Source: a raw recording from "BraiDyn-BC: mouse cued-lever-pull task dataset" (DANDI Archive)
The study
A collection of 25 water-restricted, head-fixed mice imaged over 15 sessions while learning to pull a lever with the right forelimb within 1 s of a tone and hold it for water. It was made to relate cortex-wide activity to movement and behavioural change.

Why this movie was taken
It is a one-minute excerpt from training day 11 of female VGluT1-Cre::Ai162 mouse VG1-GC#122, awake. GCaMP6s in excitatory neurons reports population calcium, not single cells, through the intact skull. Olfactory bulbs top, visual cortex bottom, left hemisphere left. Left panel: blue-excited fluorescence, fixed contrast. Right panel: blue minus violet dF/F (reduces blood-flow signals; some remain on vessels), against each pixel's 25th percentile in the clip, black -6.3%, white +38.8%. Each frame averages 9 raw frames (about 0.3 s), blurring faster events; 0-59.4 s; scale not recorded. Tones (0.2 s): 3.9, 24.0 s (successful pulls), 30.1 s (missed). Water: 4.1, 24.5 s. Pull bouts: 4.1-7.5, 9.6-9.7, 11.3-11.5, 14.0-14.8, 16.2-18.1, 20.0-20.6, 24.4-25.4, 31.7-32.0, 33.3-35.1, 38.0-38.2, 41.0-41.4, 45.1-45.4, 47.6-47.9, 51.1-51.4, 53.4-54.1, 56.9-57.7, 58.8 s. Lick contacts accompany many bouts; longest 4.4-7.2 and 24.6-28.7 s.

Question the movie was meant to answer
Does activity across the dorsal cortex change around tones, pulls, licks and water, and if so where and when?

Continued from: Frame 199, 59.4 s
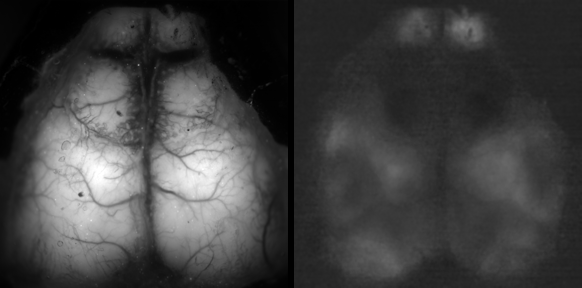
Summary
Excitatory neurons of the dorsal cortex cycle through a few area-specific, largely bilateral patterns, probably shaped by thalamic input, callosal coupling, movement and internal state. Limb somatosensory cortex with adjoining motor cortex waxes and wanes with behaviour: it is active with licking and body movement at 0.0 s, rises around or after almost every pull bout (for example 15.0, 25.8, 38.7, 45.6 and 57.6 s), and is usually near or below reference just before one. Its mean level follows the load sensor's body movement across the clip (rank correlation 0.71 over 2 s bins). Medial frontal and lateral cortex often rise together while limb cortex is low (3.6, 13.5, 30.6, 37.2, 43.8, 50.7 s).

Six brief bursts recruit frontal motor and lateral, probably whisker and orofacial, cortex, peaking at 17.1, 23.4, 33.3, 45.0, 53.4 and 55.8 s, with limb cortex less active. Visual and posterolateral cortex burst separately at 8.1, 31.5 and 44.7 s, with a weaker event at 18.3 s, and the third is followed directly by a frontal-lateral burst. Most bursts largely decay within about 0.6-0.9 s, so spiking was brief; some end in deep suppression (9.3, 19.5, 54.9 s), through inhibition, withdrawn drive or residual blood-volume change. The olfactory bulbs tend to rise about half a second after limb cortex and are raised at the end, perhaps with sniffing.

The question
Yes for pulls, not for the tone. Limb and anterolateral cortex change most consistently: limb cortex goes from a median of about -2% just before a bout to about 11% around its release, a rise far beyond that found at shifted times. Single bouts vary, as limb cortex falls during the pull at 16.8 s, and it is also active without a pull. Any left bias is small, and the right is stronger at 21.3 s, so right-forelimb feedback is at most part of the cause. Medial frontal cortex tends to rise within the second before pulls. Both rewarded periods include limb activity (6.3-7.5, 25.2-28.8 s), but water, licking and pulling overlap and cannot be separated. No clear tone response appears: one tone met a pull within 0.2 s, one a decaying burst (24.0 s), and the missed one was followed at 30.6 s by frontal-lateral activity that also occurs without tones. Frontal-lateral bursts peak around three pull onsets (33.3, 45.0, 53.4 s), but two of these build beforehand, two lack a pull (23.4, 55.8 s), and roughly one coincidence is expected by chance.

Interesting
1. The frontal-lateral bursts are abrupt, stereotyped and often stronger on the right. They could reflect whisking, facial movement or arousal. They could also be hypersynchronous discharge, which in some GCaMP6 lines is bilateral, anterolateral and occurs at about 0.1-0.5 per second, although VGluT1-driven Ai95 mice showed none (PMC5604087). Bursts at about 0.1 per second here fall within that range. I am confident they recur and unsure of the cause. Face video, pupil tracking and local field potentials, with control mice expressing GCaMP differently, would separate these.

2. Limb cortex re-activates after the burst at 45.0 s and outlasts the one at 53.4 s, which accompany pulls, but not the pull-free ones at 23.4 and 55.8 s; after 33.3 s, despite a long pull, it stays weak. Movement feedback may re-engage it while frontal drive ends. Confidence is low, with so few events. Aligning many bursts to forelimb tracking, and silencing forelimb afferents, would test this.

3. Lateral and frontal cortex share their left-right imbalance (right at 33.0 s, left at 43.2 s; correlation 0.8 across the clip), suggesting whisker sensory-motor coupling. I am fairly confident in the pairing for this clip, less in the areas. Whisker mapping, one-sided whisker trimming and focal optogenetic silencing would test it.

